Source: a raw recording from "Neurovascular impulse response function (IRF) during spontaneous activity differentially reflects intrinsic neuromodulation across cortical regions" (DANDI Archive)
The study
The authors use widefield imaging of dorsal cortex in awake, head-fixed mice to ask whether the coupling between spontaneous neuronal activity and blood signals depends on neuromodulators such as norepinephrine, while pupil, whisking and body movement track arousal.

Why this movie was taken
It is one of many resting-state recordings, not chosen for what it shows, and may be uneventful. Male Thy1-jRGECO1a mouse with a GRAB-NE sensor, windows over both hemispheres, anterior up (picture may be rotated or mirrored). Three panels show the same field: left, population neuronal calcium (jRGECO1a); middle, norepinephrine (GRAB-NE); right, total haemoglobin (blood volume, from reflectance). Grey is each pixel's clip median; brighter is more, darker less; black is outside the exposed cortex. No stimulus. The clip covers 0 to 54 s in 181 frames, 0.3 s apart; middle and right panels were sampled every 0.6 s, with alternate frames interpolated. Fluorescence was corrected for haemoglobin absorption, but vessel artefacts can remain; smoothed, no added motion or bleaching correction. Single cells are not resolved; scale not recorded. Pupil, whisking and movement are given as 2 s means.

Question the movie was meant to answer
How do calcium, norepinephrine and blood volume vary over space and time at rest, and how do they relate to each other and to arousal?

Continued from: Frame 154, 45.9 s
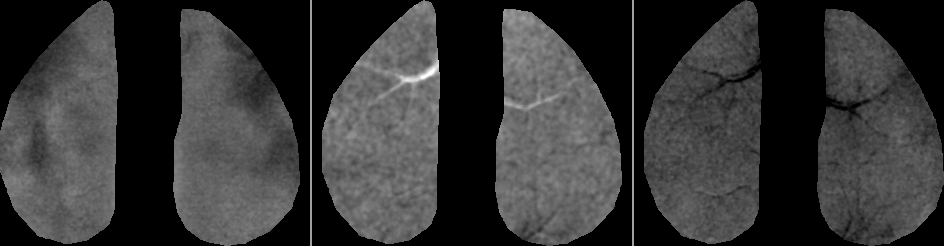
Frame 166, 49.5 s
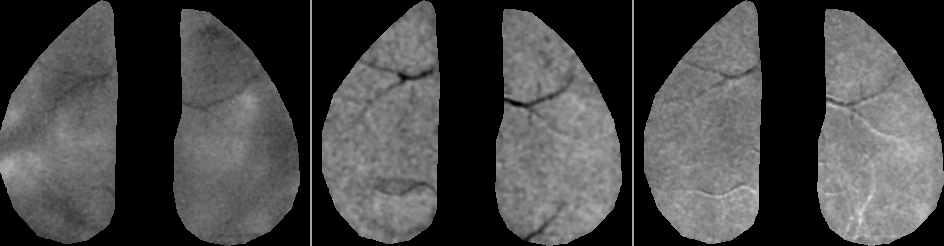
Excitatory populations fire one lopsided burst, and the vessels may answer it locally, though only briefly. Just before it, at 46.2 s, the large anterior vessels lose haemoglobin signal sharply, as at 25.8 s, and regain it within 0.6 s; early emptying of draining veins as movement picks up could do this. By 46.5 s jRGECO1a is intense in anterolateral and central foci of one hemisphere, with only a modest rise opposite. The burst fades by 47.1 s, and troughs then spread until 48.9 s, when calcium is about 2% below median on both sides. At 49.2 s paired lateral and anterolateral foci ignite together, leaving a lateral assembly in one hemisphere by 49.5 s. A widespread pause followed by mirrored firing suggests linked areas released together from inhibition or lost drive.

Total haemoglobin jumps bilaterally by 46.8–47.1 s, probably too early and widespread for local dilation alone. As it falls at 47.7 s, a patch near the burst stays raised, consistent with dilation, but is mostly lost by 48.3 s. Volume refills by 49.5 s, more on the burst side. Posterior branches, dark at 46.2 s, reverse contrast by 46.8 s, which again points to veins or movement.

Tissue GRAB-NE sinks to its low at 48.0 s, then climbs by 48.6–48.9 s, after the burst. Renewed release is possible, but its vessels darken and the pupil is at its smallest of the clip, so contamination is likelier.

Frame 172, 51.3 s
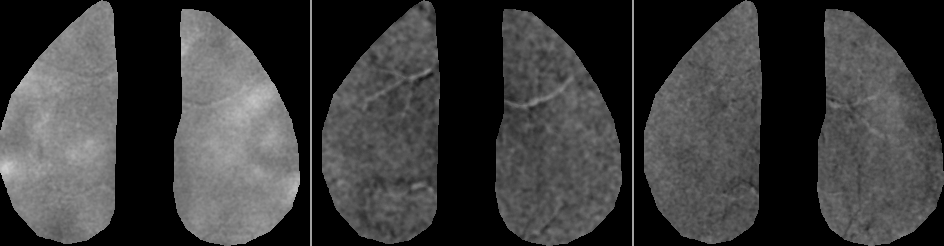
Excitatory populations shift from isolated assemblies to a broad bilateral rise as blood volume drains. The lateral jRGECO1a focus of 49.5 s becomes a trough within 0.3 s, then nearby foci return. From 50.7 s calcium climbs on both sides, with anterolateral and lateral foci by 51.3 s. Whisking is high and the pupil begins to widen, so mild arousal may drive the rise. The foci are probably neuronal, but the rise also lifts frontal cortex, which earlier bursts usually spared, so falling haemoglobin absorption may inflate it.

Total haemoglobin peaks near 49.8 s, mostly in the hemisphere of the 46.5 s burst, then falls steeply by 51.0 s. Its anterolateral cortex stays slightly fuller, compatible with local dilation from that burst or the 49.2–49.5 s activity. A thin longitudinal branch darkens at 50.1–50.7 s, before most of the tissue fall, but it is the straight, vein-like branch that stayed dark when the arteries filled at 15.6 s, so it probably reports venous volume or movement rather than arterial constriction.

Tissue GRAB-NE falls alongside haemoglobin to a low at 51.0 s. Waning norepinephrine would not explain a loss of volume, and so fast a shared drop looks partly optical.

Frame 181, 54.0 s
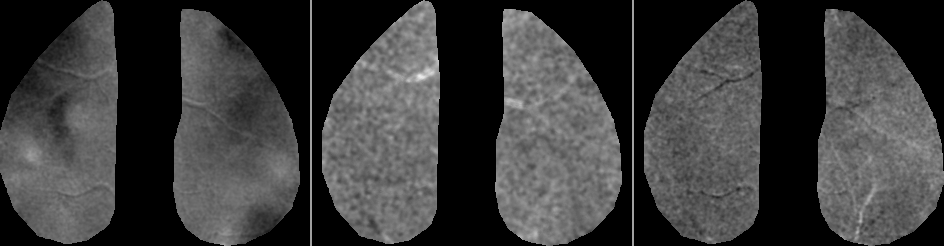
Excitatory populations end the recording with a burst that quickly gives way to withdrawn drive or inhibition. The bilateral rise fades to small foci by 52.2 s, then jRGECO1a surges at 53.1 s across central and lateral cortex, mainly in one hemisphere. By 54.0 s deep, roughly mirrored anterolateral and frontal troughs have opened, leaving small lateral foci and a posterior trough on the burst side.

Just before the burst, the large anterior vessels and their branches lose haemoglobin signal sharply at 52.8 s, then recover within 0.6 s. This repeats the events at 25.8 and 46.2 s, and again comes at the edge of a calcium burst with movement rising, which favours venous emptying, compression or brain movement. Frontal calcium does not rise during this haemoglobin minimum, weakening my suggestion that falling absorption inflated it at 51.3 s.

Tissue GRAB-NE climbs from 51.6 to 53.4 s through both the haemoglobin fall and its recovery, while the pupil widens slightly, so arousal-linked release is plausible, though movement contributes. A posterior branch brightens on the burst side, but it is one of the vein-like branches rather than part of the network that filled at 15 s, so it does not show dilation. The recording ends too soon to tell whether arteries respond.

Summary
Excitatory neurons, diffuse norepinephrine input and blood vessels shared this resting cortex without a fixed relation. jRGECO1a calcium moved between small, often mirrored but unequal assemblies, punctuated by bilateral or lopsided bursts near 6.0, 14.4–15.3, 25.8, 38.4, 46.5 and 53.1 s. Linked sensorimotor areas were probably recruited together, while deep troughs (9.0, 29.1, 48.9, 54.0 s) suggest local inhibition or lost drive. One cortex-wide drop at 1.8 s lasted a single frame and may be a down state or a fault.

After the 14.4 s burst, pial arteries filled by 15.0 s over central and posterior cortex, and midline trunks stayed filled until about 19.8 s, as activity-driven dilation would predict. It was the only strong arterial filling of the clip. Later bursts gave weak, brief or absent filling: tissue volume stayed low at 27.9 and 39.6 s and drained after 44.4 s. Shared vascular tone, constriction (best supported near 28–29 s) or movement probably masked local coupling.

Tissue GRAB-NE changed broadly, rising around the 14.4 and 25.8 s bursts and at 20.4 s without a matching burst. Locus coeruleus release is plausible, but one-sample reversals (9.0 s) and flipping vessel contrast show optical contamination.

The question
The movie answers partly. Calcium was the most regional signal, its patterns changing within a few tenths of a second; norepinephrine and blood volume were mostly shared across both hemispheres. Calcium led regional filling convincingly once (14.4–17.4 s), and perhaps weakly near 6.6, 30.6 and 47.7 s. Over the clip the calcium–volume correlation peaked at only 0.4, at a 0.6 s lag, and vanished after 22 s. Another recording of this mouse shows two pupil-linked bursts, each followed by the same arterial filling, so strong coupling seems to need a large arousal burst.

Arousal tracked the pupil more than movement: 2 s means of GRAB-NE and calcium correlated with pupil at 0.63 and 0.55, but with whisking or movement at no more than about 0.2. The pupil widened from 27 to 34% around the 14.4 s burst and was smallest late, when GRAB-NE was low. These links are not specific, however. In a control mouse with a mutant sensor designed not to respond to norepinephrine, the signal fluctuated as much and also rose with the pupil. GRAB-NE rose and fell with volume (0.57 at zero lag), so whether norepinephrine alters coupling remains unanswered.

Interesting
1. The large anterior vessels, probably draining veins, lost haemoglobin signal at 11.4, 25.8, 46.2 and 52.8 s and recovered within about 0.6 s, each time at or just before a rise in calcium. In other mice, large draining veins lose haemoglobin at the start of locomotion, before cortex fills (PMC11931294), so an arousal-linked venous emptying is possible. I am confident of the events, but brain movement is not excluded. Two-photon vessel diameter with brain-motion tracking would separate them.

2. Frontal cortex filled less and drained sooner than central cortex after the 14.4 s burst, but refilled first at 43.2–44.4 s. Its weaker calcium explains the former without constriction; regional vascular tone may explain the latter. Confidence is low; local adrenergic blockade with arteriole imaging could test it.

3. One lateral site was active at 42.3 s, a trough by 42.6 s and active again at 43.8 s. It could be a sensory area alternately driven and inhibited. Confidence is moderate for the switching, low for inhibition. Whisker mapping with interneuron imaging or silencing would test this.

